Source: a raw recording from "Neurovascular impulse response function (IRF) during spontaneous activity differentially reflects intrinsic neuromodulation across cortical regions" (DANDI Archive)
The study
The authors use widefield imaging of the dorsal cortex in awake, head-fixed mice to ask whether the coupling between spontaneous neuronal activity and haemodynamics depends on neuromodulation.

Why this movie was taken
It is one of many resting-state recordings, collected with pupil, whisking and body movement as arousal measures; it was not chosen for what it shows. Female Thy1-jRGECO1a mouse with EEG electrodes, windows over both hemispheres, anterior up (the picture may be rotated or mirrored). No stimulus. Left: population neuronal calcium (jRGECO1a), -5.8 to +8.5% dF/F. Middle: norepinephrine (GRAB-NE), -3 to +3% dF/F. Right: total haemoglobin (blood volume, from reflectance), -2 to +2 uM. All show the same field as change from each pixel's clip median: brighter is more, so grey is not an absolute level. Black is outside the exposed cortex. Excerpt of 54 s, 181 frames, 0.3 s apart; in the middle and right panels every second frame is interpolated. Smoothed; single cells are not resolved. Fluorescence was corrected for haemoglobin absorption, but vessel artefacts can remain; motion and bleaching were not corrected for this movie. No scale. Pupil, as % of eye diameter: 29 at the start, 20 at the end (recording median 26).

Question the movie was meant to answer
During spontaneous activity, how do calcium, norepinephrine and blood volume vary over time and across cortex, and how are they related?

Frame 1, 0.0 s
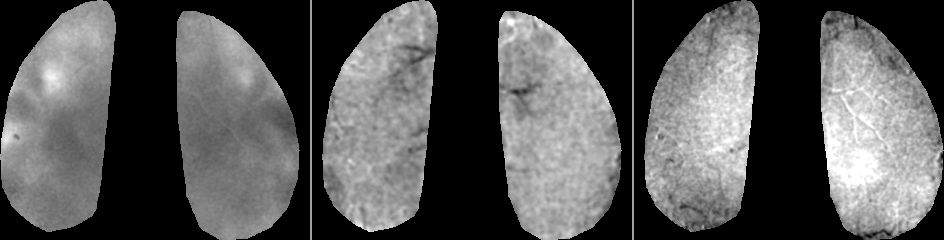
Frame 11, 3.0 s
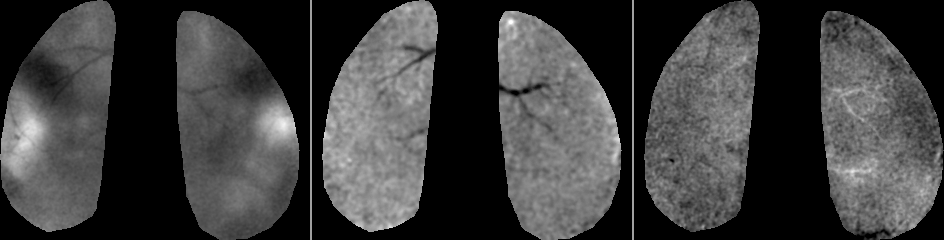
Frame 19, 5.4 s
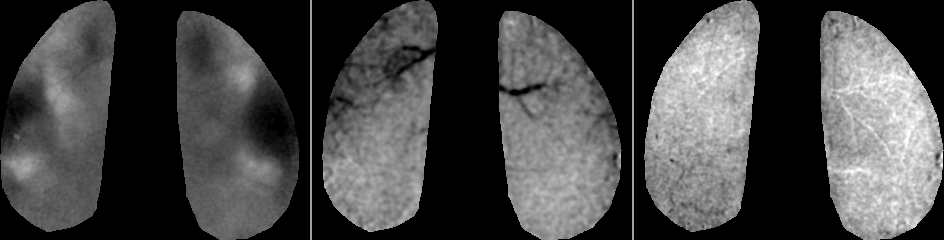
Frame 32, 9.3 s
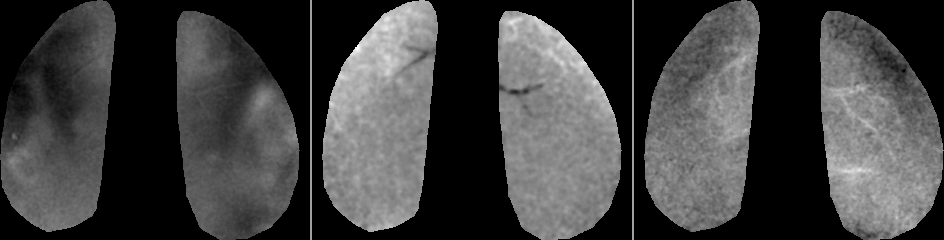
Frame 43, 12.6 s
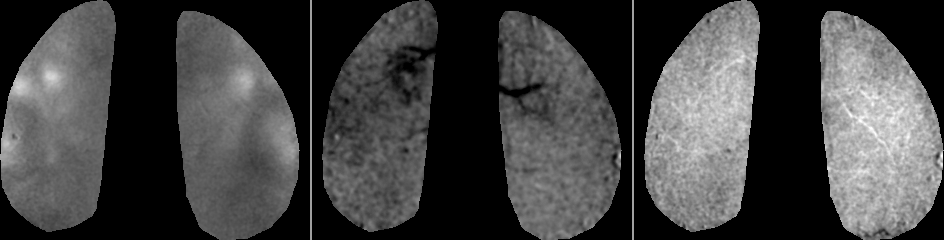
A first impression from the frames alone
The same small bilateral cortical site appears as an isolated active spot or as an isolated silent hole inside active tissue. Seen: a compact anterolateral calcium focus fires alone at 0.0, 1.5, 12.6 and 21.9 s, with a mirror partner. At 36.9 s what looks like the same position is a small dark hole ringed by active tissue in one hemisphere, with a similar dark spot opposite. In one hemisphere it is also a dark spot at 35.7 and 47.7 s. The earlier notes treat anterolateral cortex as one region that is on or off. Inference: this may be a discrete functional module, such as one body-part representation or premotor patch, with its own up and down timing, held silent by local inhibition or refractoriness while its surround fires. A ring left by a wave that has already passed through the site is an alternative. Apparent suppression is relative to the clip median.

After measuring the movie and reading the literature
One cortical patch switches partly apart from its surroundings
In two resting mice with small pupils, a patch at matching positions in both hemispheres (possibly the forepaw touch area) often lights up alone and, less often, stays quiet while the tissue around it is active; the cause is untested.

What could not be tested comes first: the patch's identity (no scale, atlas or sensory map), the cause of its quiet episodes, and timing finer than 0.3 s.

In a quietly resting mouse with small pupils, one small anterolateral patch behaves as a unit. Its local calcium contrast varies most in the searched anterolateral boxes, at mirror positions, and the two sides vary together relative to their surroundings (r = 0.76, shift-null max 0.18).

Both appearances the reader described are real. The patch stands above all eight surrounding sectors in 29 left and 28 right of 181 frames, 17 shared (null max 9), and lies below all eight in 9 and 6, 3 shared (null max 2). The two sites top the full grid for holes; isolated spots also occur elsewhere, up to 23 frames. Average spots and holes share a centre within 2 px. The hole at 36.9 s is bilateral, and so is the episode around 47.7 s.

The 'silence' is relative. In enclosed holes the patch lies at about the 20th to 70th percentile of its own values, usually below its median but far from its floor. Site and ring still correlate at about 0.82, and their difference is continuous. It is a module that sometimes does not join in, not a two-state switch.

Whether holes follow the patch's own firing is unresolved. With loose holes, preceding spots were rarer than base rate in 6 of 6 site-movie pairs, but with enclosed holes and a fairer base rate the result is mixed, on 3 to 7 episodes each. No consistent delay was found, and a passed wave or refractoriness stays possible.

Bilateral spot pairs recur in 2 of 4 other movies: the same mouse at the same coordinates, and a second mouse. Shared enclosed holes recur in only 1 of 4, two frames in the second mouse, and in none of the same mouse's other run. A one-hemisphere mouse has a candidate site; a fourth mouse has no clear counterpart. The claim therefore covers two mice.

If pixels are 20 um, as typical of a closely matching microscope, the patch is about 0.5 mm wide and 2.6 mm lateral, near forelimb S1 at 2.4 mm. That is inference; a mouth patch is possible.

Nearest known work is PMC7026117, spontaneous limb and whisker S1 motifs, with bilateral S1 fluctuations in PMC6510533. What remains new is the patch dropping out, sometimes on both sides, inside active tissue. The record does not mention it, and the source paper was not available. Display limits, smoothing and median subtraction are unlikely to produce a patch that flips sign. Verdict: a real pattern and a modest new case of a known kind.

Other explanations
1. Refractoriness, or a ring left by a wave that crossed the site: about 15%, not excluded. With loosely defined holes a local spot preceded onset within 1.8 s less often than base rate in 6 of 6 site-movie pairs, but that base rate includes frames inside spots. With enclosed holes and non-spot, ring-raised frames as base it is mixed: main L 0.43 vs 0.38 (7 episodes), R 0.50 vs 0.32 (4); rec_16137905 L 0.00 vs 0.35 (3), R 0.25 vs 0.26 (4); rec_16137871 L 0.67 vs 0.59 (3), R 0.40 vs 0.59 (5). Post-spot dip: none beyond null left, marginal right in the main movie; near or past the null at 2.1-2.4 s in rec_16137871. Waves faster than 0.3 s would be missed.
2. Active local inhibition: about 10%, untestable. Site is often somewhat below its median in holes but never at its floor; scatter from the active ring could hide suppression.
3. Vessel or haemoglobin artefact: under 5%. The patch is round and unlike visible vessels, but right calcium-GRAB local correlation reaches -0.54 at 1.2 s lag, probably residual haemoglobin in green; left at most 0.11 in size.
4. Wave edge mistaken for a hole: true of some loosely defined holes; the 8-sector rule excludes it.
5. Chance: unlikely for shared spots; for shared holes 3 frames vs null max 2, from 2 episodes, so thin.

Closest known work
Nearest: PMC7026117 (opened, passages): spontaneous depolarisations matching forelimb, hindlimb or whisker templates, anaesthetised and in quiet wakefulness. Same: body-part S1 modules activate spontaneously. Differs, and what is left as new: the same small patch dropping out, sometimes on both sides, inside active tissue.
PMC6510533 (opened, passages): ongoing activity largely bilateral, strong in S1. Differs: area-scale.
PMC6814845 (opened, passages): limb-evoked S1 responses with homotopic secondary response; spontaneous connectivity. Differs: no drop-out in passages read.
PMC6342525 (opened, passages): many sleep waves spatially confined; local NREM via thalamic reticular nucleus. Differs: sleep, no patch map.
PMC11642753 (opened, passages): hand S1 coordinates; evoked activity.
PMC11177117 (opened, passages): closely matching microscope, pixel size.
PMC8046433, PMC11136495: search result only, not opened.

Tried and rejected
Fixed delay after own firing: event-triggered averages, shift-null lag curves, hole history with two base rates: no consistent delay, few episodes. My first reading that holes are clearly rarer after spots did not survive the fairer base rate. My first statement that the site sits at its median in holes came from a loose rule that selects raised rings; enclosed holes are usually below median. Random positions understated spots elsewhere (max 9; full grid 23). In rec_16137905 a lateral-edge position has more spots (28) than the site (18). The loose hole rule counted wave edges and scored high at the lateral margin, so it was replaced by 8 sectors. Movement coupling: inconsistent.
Processing: display saturation is about 0.2% of pixels at each end. Median subtraction makes levels relative and cannot by itself make a transient patch that is bright in some frames and dark in others; smoothing (0.8-1.5 px) is far below patch size. The 54 s excerpt limits counts; 0.3 s sampling limits timing. The mutant-sensor movie has no calcium panel and was not opened.

